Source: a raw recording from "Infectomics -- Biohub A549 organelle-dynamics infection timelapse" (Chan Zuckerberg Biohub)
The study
The archive films live A549 human lung adenocarcinoma cells carrying fluorescent reporters, in 3D over time on a combined label-free and light-sheet microscope, uninfected or infected with Zika or dengue virus, to follow organelle dynamics. With this marker there are 30 Zika fields (five wells) and 6 uninfected control fields (one well).

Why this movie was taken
It is one field of the Zika series (MOI 5), not chosen for what it shows, so it may be uneventful. Left panel: fluorescence, green = TOMM20 (mitochondria), magenta = pAL17 (viral infection reporter). The record does not describe pAL17's design; from general knowledge, flavivirus sensors of this kind are anchored in the endoplasmic reticulum and move into the nucleus once cut by the viral protease. Right panel: label-free phase of the same field, one plane. 61 frames, 30 min apart, 5 h to 35 h after infection (taking the archive's 'hours post perturbation' as the first frame); 0.227 µm per pixel. Fluorescence is a projection that may not span the cells' whole depth, shown with gamma 0.7 and fixed contrast; the brightest parts can saturate. Bleaching, drift and focus are uncorrected. Fields of one well can overlap.

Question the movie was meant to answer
In cells exposed to Zika virus, do the mitochondria, the reporter's distribution and brightness, and the cells' appearance in phase change over these 30 h, and if so when and in which cells?

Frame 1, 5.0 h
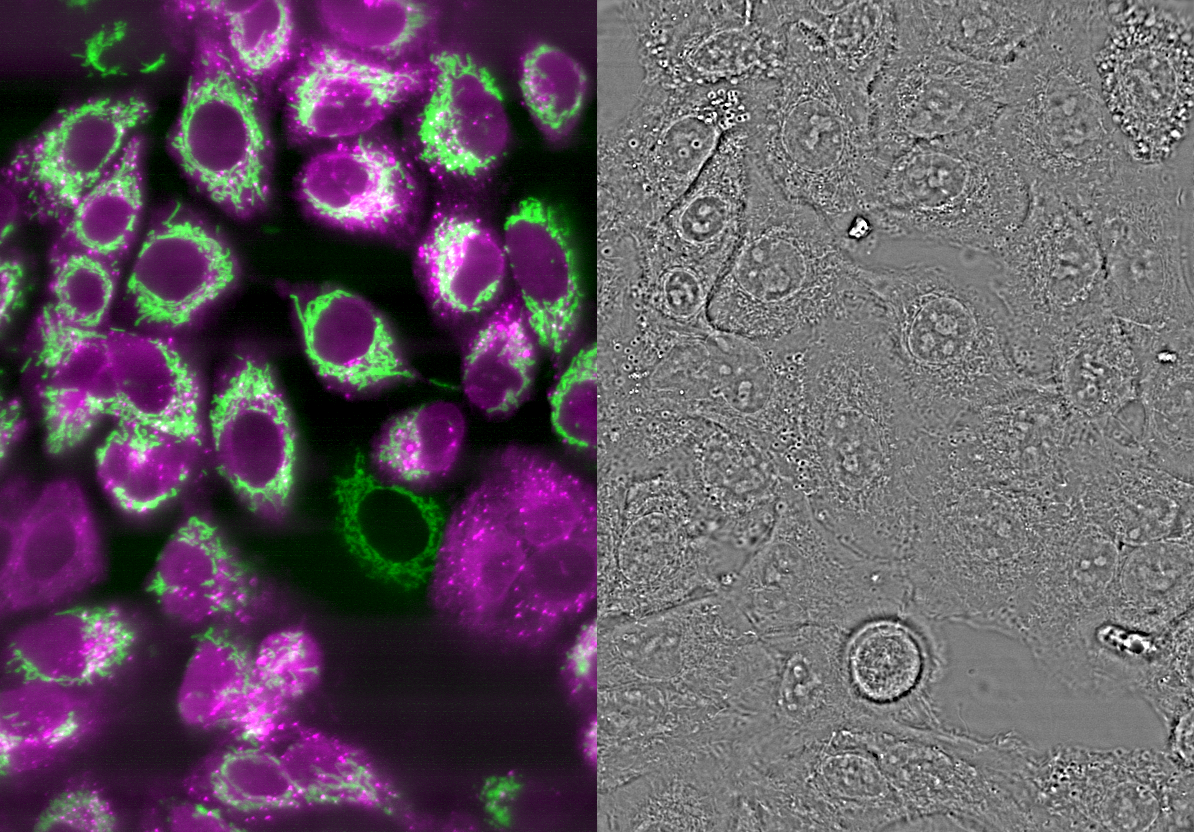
These are A549 lung epithelial cells growing as a flat, nearly confluent sheet. TOMM20, a receptor of the protein-import complex in the mitochondrial outer membrane, outlines mitochondria that normally move along microtubules, fuse and divide. Zika replicates on remodelled ER membranes, and the viral protease NS2B-NS3 cuts the viral polyprotein. If pAL17 is an ER-anchored protease sensor, cleavage should shift its signal into the nucleus. The experiment asks whether, and in which cells, that happens alongside mitochondrial or whole-cell damage.

At 5 h most cells look healthy: thread-like mitochondria wrap the nucleus or gather on one side, and phase shows spread cells with distinct nucleoli. Reporter already fills many nuclei, alongside cytoplasmic haze and bright puncta that may be vesicles or aggregates. So early after viral entry, nuclear signal alone cannot identify infection; it may be uncut or background reporter, and each cell needs comparison with its own later state.

Expression is also uneven. One cell has TOMM20 but almost no reporter, while a few large cells have reporter with little TOMM20, probably reflecting unequal transgene expression. One cell is rounded, either dividing or detaching, and another is packed with refractile vesicles or droplets. With a single time point, neither can be attributed to Zika.

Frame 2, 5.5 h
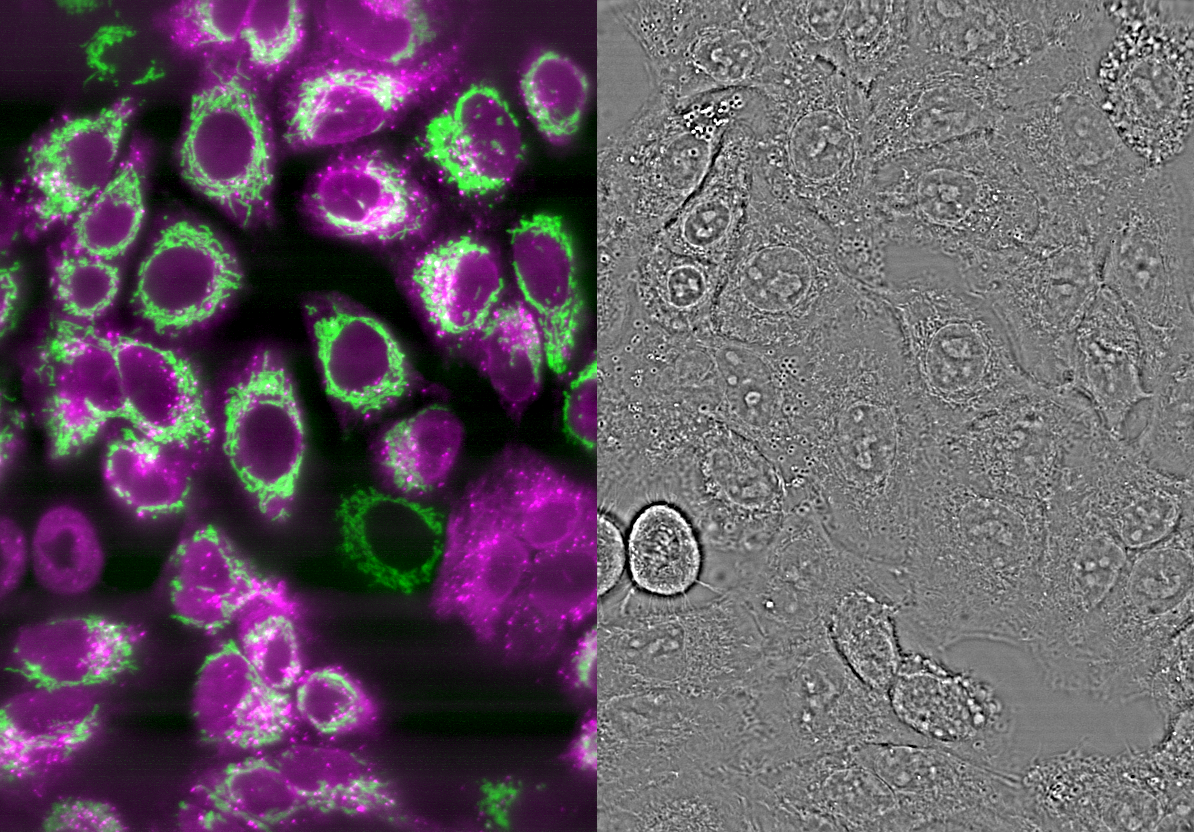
The rounded cell from the first frame was dividing, not detaching: two smaller cells now lie where it stood, each with a reporter-filled nucleus encircled by mitochondria, and phase shows both flattening back down. Each daughter therefore inherited part of the TOMM20-labelled mitochondrial network, and this cell could still complete mitosis after viral exposure.

Another cell has meanwhile rounded up. The flat, reporter-rich, TOMM20-poor cell on the other side of the sheet is now a refractile sphere with thin retraction fibres, beside a second rounded body. Its reporter surrounds a dark centre, probably condensed chromosomes excluding it. Mitotic entry is the likeliest explanation, and the pair may already be sister cells, but early death cannot yet be excluded.

Most other cells keep thread-like mitochondria that merely rearrange, and their nuclear reporter shows no clear gain. Neither rounding nor reporter geometry yet points to Zika, since mitosis itself redistributes nuclear proteins when the envelope opens.

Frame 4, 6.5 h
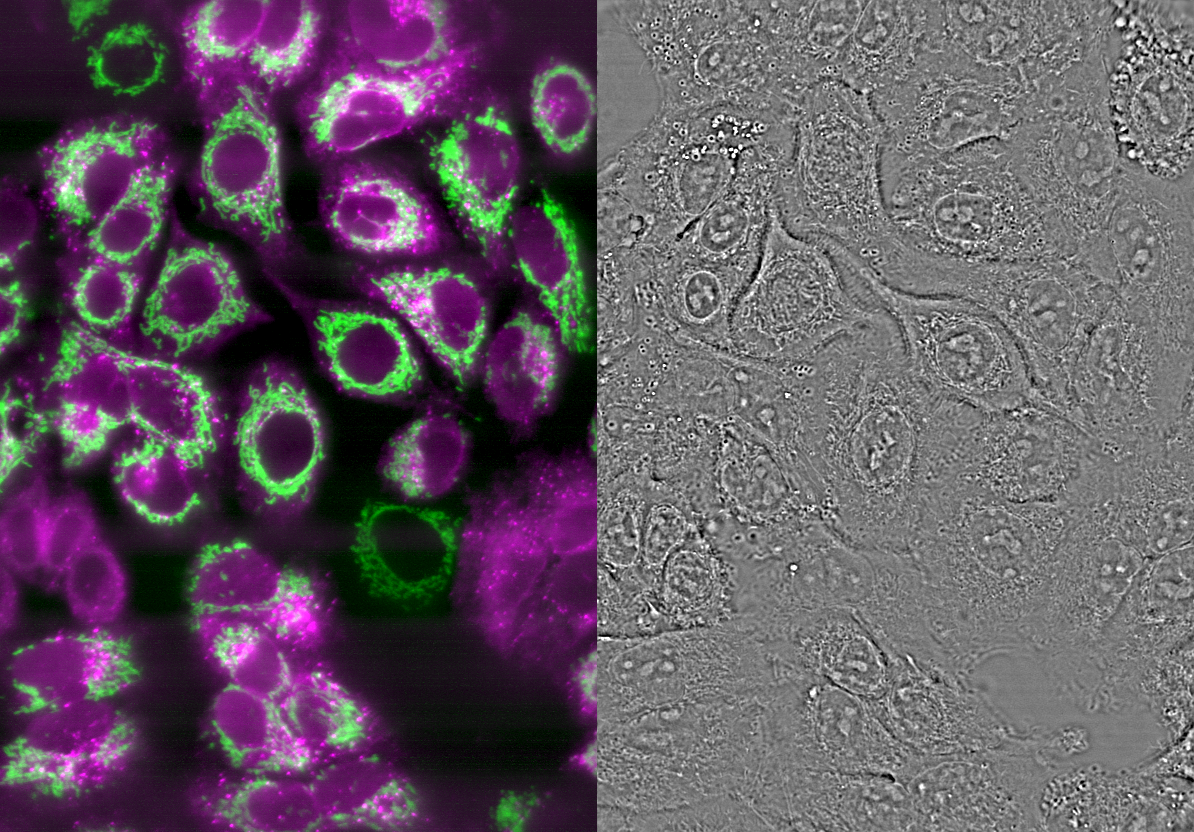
The rounded, reporter-rich cell was in mitosis, not dying. By 6.0 h two smaller refractile spheres replaced it, and by 6.5 h they had flattened, with reporter-filled nuclei visible again. The dark centre at 5.5 h therefore fits condensed chromosomes excluding reporter. Its rounded neighbour was probably a second mitotic cell rather than its sister, since about four reporter-bearing bodies now occupy the area, though the image edge cuts some off. The earlier daughters have also respread, so at least two divisions have been completed after virus exposure.

In the middle of the sheet, cells pull into angular shapes with tapered extensions, and thicker phase edges separate them from flatter neighbours. Cells retracting their margins before mitotic rounding would look like this, as would contraction and crawling; a focus shift could exaggerate the edges, and the shape is not specific to infection. Their mitochondria follow the changing cell shape but stay thread-like, and nuclear reporter shows no sustained gain, so nothing yet marks a cell as infected.

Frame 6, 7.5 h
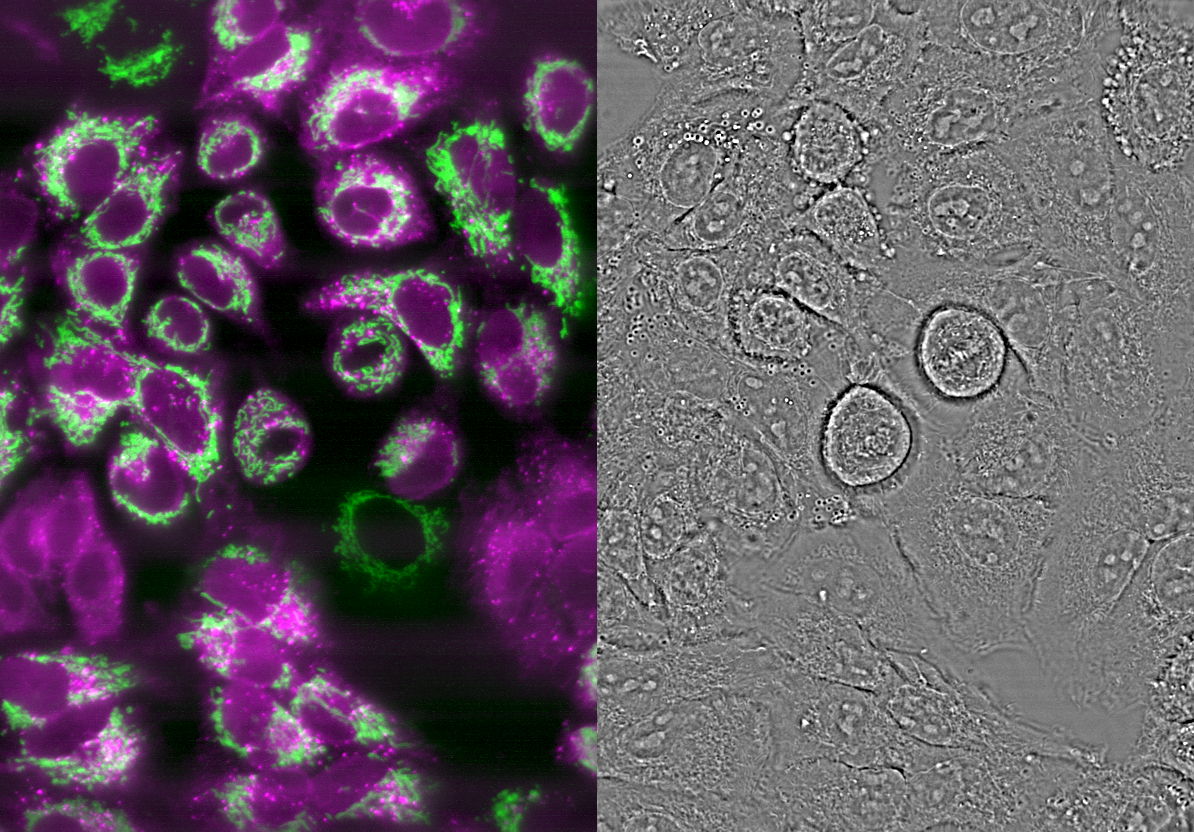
A run of neighbouring cells is passing through mitosis. Two of the angular cells rounded up by 7.0 h, one of them already pinched in two by its cleavage furrow, and by 7.5 h both have become daughter pairs. Two more neighbours are now refractile spheres, and one shows a bar of aligned chromosomes in phase, as in metaphase. The angular shapes were, in several of these cells, retraction before mitotic rounding.

In the rounded cells, TOMM20 threads lose their tight nuclear ring and spread through the cytoplasm as shorter, separate pieces, sparing the chromosomes. In other cells, CDK1 promotes this through the fission protein Drp1, which helps share mitochondria between daughters. The new daughters already have mitochondria wrapped around reporter-filled nuclei, so both changes reverse within about 30 minutes, fitting mitosis rather than Zika damage. Clustering may reflect shared ancestry. Non-dividing cells show no clear nuclear gain of reporter.

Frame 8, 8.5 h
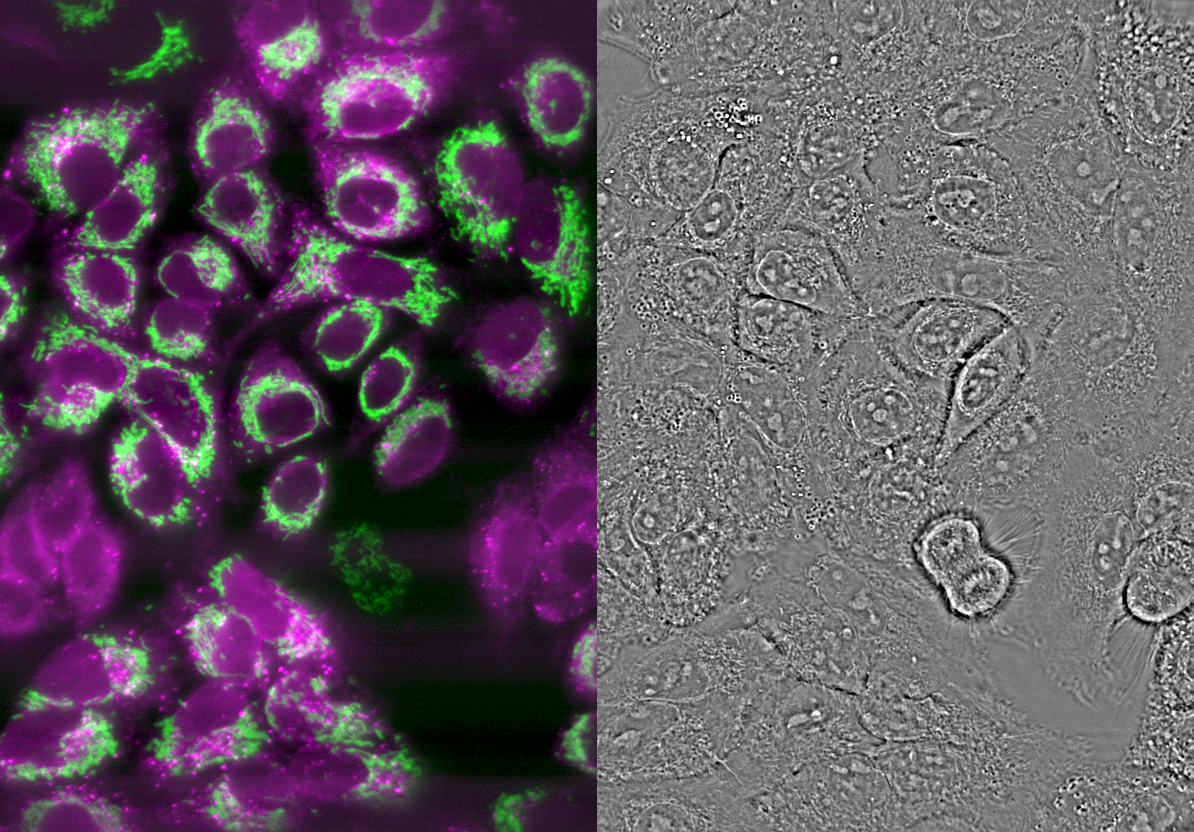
Cells keep dividing on a normal timetable. Both spheres seen at 7.5 h, including the one in metaphase, had become daughter pairs by 8.0 h. By 8.5 h these daughters are flattening, with nucleoli visible again in phase and mitochondria closely ringing nuclei that contain reporter.

The cell with TOMM20 but almost no reporter has now entered mitosis as well. At 8.0 h it was still flat, with mitochondria around an intact-looking nuclear space. By 8.5 h it is a dumbbell, its cleavage furrow closing between the two halves, so it rounded and began cytokinesis within about 30 minutes. Its TOMM20 threads are shorter and scattered through the cell, so mitochondrial dispersal in mitosis does not require visible reporter. Retraction fibres still mark its former spread area, probably guiding respreading. A cell at the edge of the sheet is also rounding with such fibres, probably entering mitosis.

Non-dividing cells keep thread-like mitochondria and show no clear nuclear gain of reporter, so infection remains undetected rather than excluded.

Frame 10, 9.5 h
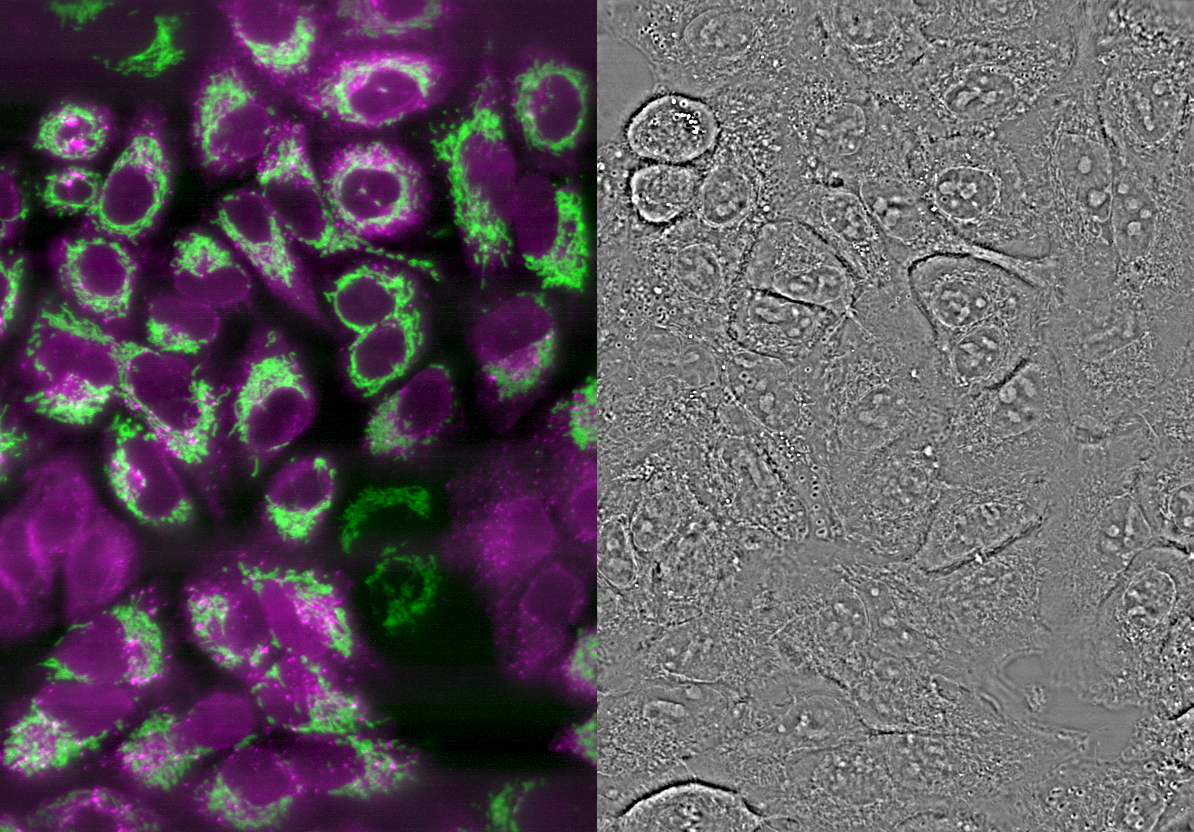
Another cell has divided normally, this time one carrying a cluster of refractile vesicles and reporter puncta beside its nucleus. It was flat at 8.5 h, a sphere at 9.0 h with TOMM20 fragments around a dark centre, and two rounded daughters by 9.5 h. Both already have mitochondrial rings, but one holds more of the granules and reporter clumps. Vesicle loading therefore did not block mitosis, and the clumps look like inherited cytoplasmic material rather than nuclear reporter.

The reporter-poor cell finished cytokinesis by 9.0 h, and its daughters remain reporter-poor as they flatten. The rounded edge cell had respread by 9.0 h, so I may have misread its end of mitosis as entry; no division was seen. A cell at another edge has now rounded.

One interphase cell has narrowed to a long process carrying a file of mitochondria, probably along microtubules as it moves or retracts. Its network stays thread-like, and non-dividing cells show no clear nuclear reporter gain.

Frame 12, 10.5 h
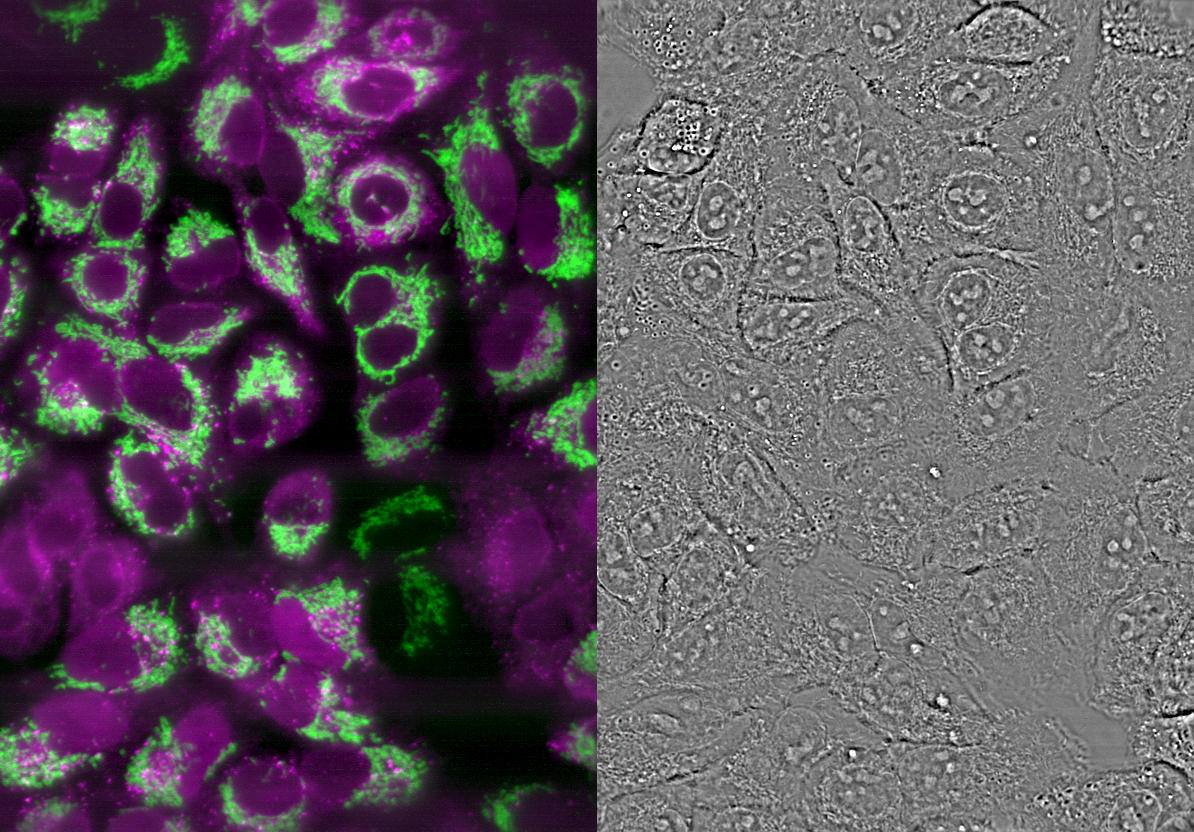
The vesicle-bearing cell has completed division, but its daughters respread at different speeds. The one with fewer granules was already flattening by 10.0 h, while its sister stayed raised and by 10.5 h is an angular cell packed with refractile vesicles, supporting unequal inheritance. Their mitochondria have moved from rings into clusters on the sides facing away from each other, with the two reporter-filled nuclei between them, probably as the new microtubule arrays and spreading cytoplasm repolarise.

The edge cell rounded at 9.5 h also appears to have divided: two rounded bodies replaced it at 10.0 h and have since flattened. Another cell rounded at the opposite edge at 10.0 h and is now respreading; no division was visible.

The interphase cell's long process has shortened, its mitochondria drawn back toward the nucleus. In one central cell, mitochondria now partly cover the nucleus and cytoplasmic reporter looks more prominent, which is not the nuclear gain expected from cleavage. Mitochondria elsewhere remain thread-like, so Zika infection is still not evident.

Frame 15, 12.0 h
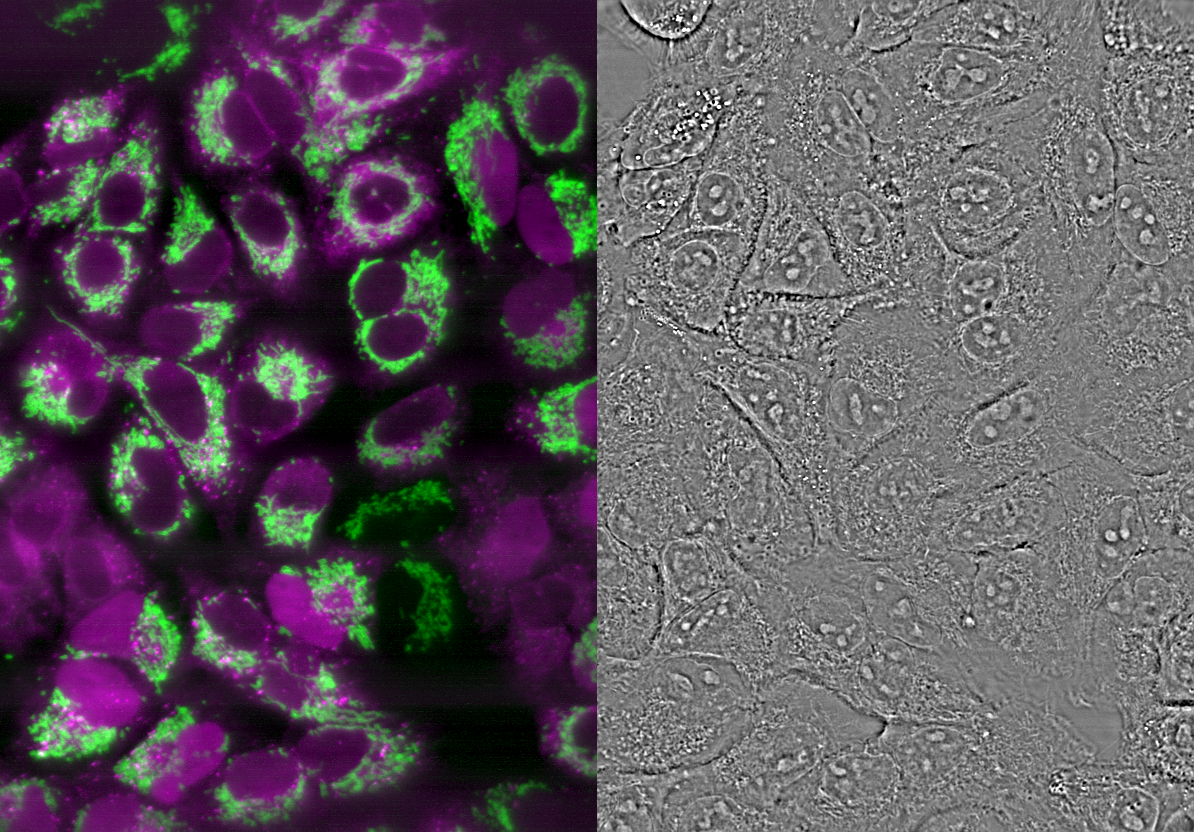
Several cells are beginning to shift pAL17 toward the nucleus, the first change here that resembles protease reporting. In a cluster across the lower sheet, nuclei gain signal relative to their cytoplasm, clearest from 11.5 h and held at 12.0 h; the strongest rises about 1.6-fold between 10.5 and 12.0 h, while reporter over the field as a whole slowly fades. In a large TOMM20-poor cell, haze and puncta give way to a distinct nucleus, and a nucleus at the upper side edge roughly doubles its signal from 10.0 h. This could mean that Zika NS2B-NS3 is now abundant enough to release reporter from the ER, but a local focus change could contribute, so persistence is the test. Most other upper nuclei stay dim, so infection may be asynchronous or some cells uninfected.

Mitochondria in the brightening cells remain thread-like, so no fragmentation accompanies the shift. Elsewhere, one tapered cell stretched again by 11.0 h, then retracted into an oval with mitochondria ringing its nucleus, while another drew mitochondria into a long process, probably along microtubules. The vesicle-packed daughter has finally flattened, its vesicles gathered to one side. A new cell has rounded at the edge, its fate still open.

